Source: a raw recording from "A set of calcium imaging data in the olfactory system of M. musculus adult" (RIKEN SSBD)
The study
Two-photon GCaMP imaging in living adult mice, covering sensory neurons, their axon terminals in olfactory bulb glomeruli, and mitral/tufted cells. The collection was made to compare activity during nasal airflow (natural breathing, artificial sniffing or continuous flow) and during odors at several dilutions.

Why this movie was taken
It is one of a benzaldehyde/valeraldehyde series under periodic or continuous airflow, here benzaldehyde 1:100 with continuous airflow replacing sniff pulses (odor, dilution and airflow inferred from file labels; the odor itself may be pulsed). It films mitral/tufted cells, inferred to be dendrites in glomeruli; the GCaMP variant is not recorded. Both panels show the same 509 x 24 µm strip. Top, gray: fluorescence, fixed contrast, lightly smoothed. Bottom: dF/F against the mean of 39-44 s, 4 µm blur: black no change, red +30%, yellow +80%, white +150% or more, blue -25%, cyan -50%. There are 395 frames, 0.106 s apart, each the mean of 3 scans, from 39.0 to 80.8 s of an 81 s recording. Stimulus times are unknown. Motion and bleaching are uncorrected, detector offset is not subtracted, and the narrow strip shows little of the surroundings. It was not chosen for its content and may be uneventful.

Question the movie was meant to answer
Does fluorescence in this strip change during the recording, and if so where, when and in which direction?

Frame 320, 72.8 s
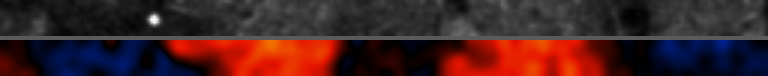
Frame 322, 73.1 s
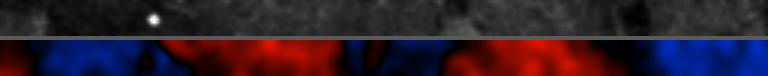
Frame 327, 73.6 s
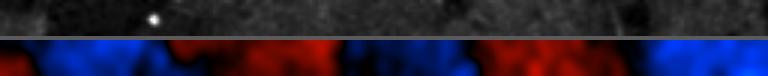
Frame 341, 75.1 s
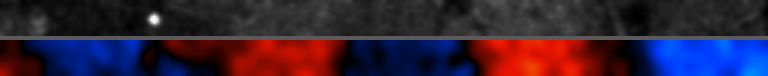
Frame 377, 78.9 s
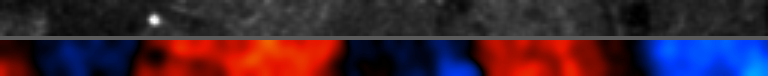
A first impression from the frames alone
Abrupt, lasting loss of fluorescence, probably at airflow offset. Seen: this area goes from near baseline to about 15% low in 0.2 s at 72.8-73.1 s, then reaches about 25% low and stays there while neighbours rise and fall. The notes report the same fall in all other trials compared, with either odor, when airflow-locked modulation stops in periodic trials. Inference: airflow itself may hold these dendrites tonically active, so the reference level is not rest. Because detector offset is not subtracted, the true fractional fall could be larger. Other work supports airflow-dependent resting glomerular calcium (PMC13116878, cited in the notes).

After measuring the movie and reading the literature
One bulb patch dims when nasal airflow stops
In six of six trials from one field of view, a patch of mouse olfactory bulb output dendrites lost 20 to 30 points of raw fluorescence about 18 seconds after odor onset, at the moment artificial nasal airflow appears to stop, which suggests but does not prove that airflow had kept it active.

Untestable here, and needed for the claim: airflow offset without odor, a flow record, a calcium-insensitive channel, and a second animal. The reading below is therefore only partly supported.

Mitral and tufted cells, the output neurons of the olfactory bulb, can be driven by nasal airflow without odor. The first reader proposed that the dendritic patch at the right end of this strip is held up by airflow and falls when it stops.

Seen: in six of six trials, both odors and both flow modes, the patch drops 20-30 points of raw dF/F about 18 s after odor onset and stays low until recording ends. In the main movie it goes from +0.2% to -20.5% within about a second and then drifts to -26%; "0.2 s" describes only the steepest part.

Projection and averaging are unlikely to have made it. The fall appears in all eight column blocks of the gray panel without the 4 um blur, contrast relative to mean is unchanged, the bead is steady across the fall, and other patches hold or rise. Three-scan averaging limits timing to about 0.1 s. The dF/F percentages depend on an unknown detector offset and on a 39-44 s reference taken while flow was probably on. The strip excludes surroundings, and an axial shift or blood-flow change cannot be wholly excluded.

In two of two periodic trials the 1.67 Hz sniff-locked signal ends as the fall begins: last peaks 72.5 and 72.4 s, fall 0.2-0.3 s later. In four of four continuous trials the interval from odor onset is 18.2-18.3 s, and trial 76, late for odor by about 0.45 s, is equally late for the fall. The end level is below the usual sniff troughs.

Against: in trial 75 the patch had already reached -17.8% after its odor response and recovered, and its decline then was as steep as at offset. Inhibition can thus produce a similar low level. Texture correlation falls to 0.71-0.82 across the event.

I commit to loss of tonic airflow-driven excitation at about 75%. Airflow offset, the calcium origin and mechanosensation are inferred; odorants in the air or inhibition at offset may contribute.

The nearest paper opened, PMC3027679, showed mitral cells silent without airflow becoming active with clean airflow. PMC13116878 showed lower basal glomerular calcium after nostril plugging; PMC3166066 found no dependence of spontaneous firing on the nerve. The probable source, Iwata et al. 2017, was unreadable. What is left is one patch's offset time course and its opposite-signed neighbors: A, B and F rise in three of three valeraldehyde trials, but not consistently with benzaldehyde.

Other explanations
1. Background or residual odorant in the airflow excites G and is lost at offset: 15-20% (overlaps with the main explanation, as flow is still the carrier). For: indistinguishable here. Against: both odors give it, 3 of 3 each. 2. Inhibition or off-response at offset as main cause: about 15%. For: F rises in 5 of 6 and A in 5 of 6 as G falls; E falls too; trial 75 shows inhibition can reach -17.8%. Against: G starts falling 0.2-0.3 s after the last periodic peak, before the slower Val rebound in F and B peaks. 3. Hemodynamic, breathing or axial-motion change: about 5%. For: no red channel, texture correlation drops. Against: steady bead, unchanged contrast/mean, opposite signs in adjacent patches. 4. Bleaching, laser or detector step: under 2%. Against: local, stimulus-locked. 5. Delayed odor after-inhibition timed from odor: about 5%. For: G's post-odor dip in trial 75. Against: that dip had recovered to -4.9% by 69-72.4 s, and the fall coincides with loss of sniff locking in 2 of 2 periodic trials.

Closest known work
Nearest opened: PMC3027679, anesthetized rat, double tracheotomy. Of 45 mitral cells, 12 changed firing when deodorized airflow was switched on; of those, 75% were silent with flow OFF and none with flow ON. It also states, citing earlier work, that continuous flow gives continuous firing. Same: odorless airflow sets resting output in some cells. Differs: spikes, rat, OFF to ON. PMC13116878 (opened): awake mouse, ratiometric calcium; nostril plugging lowered basal glomerular activity after 40-80 min. Differs: slow, all-neuron label. PMC3166066 (opened): nerve block left spontaneous bulb firing unchanged; speaks against strong peripheral drive. PMC7378796 (opened): sniff-locked GCaMP6f in output cells. PMC12506969 (opened): airflow discrimination. PMC6596515, Wu et al. 2017 on airflow-elicited bulb activity: could not be opened. Left as new: only the sub-second offset time course in one mouse dendritic patch, beside patches that rise or hold; even this may be in the unread source.

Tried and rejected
Gray-panel falls of 40-60% rejected as headline: a black level of about 0.44 of F0 is subtracted there. Exponential fits (tau 0.3-3.1 s) not used: fast drop plus slow drift. Search for 0.6-s modulation of G in continuous trials outside odor: no consistent peak, while the same measure finds it in both periodic trials. First script failed on a format error, rerun as a check. The earlier thought that the step exceeds every other step in the recording was rejected: odor-response decay in trial 75 equals it.

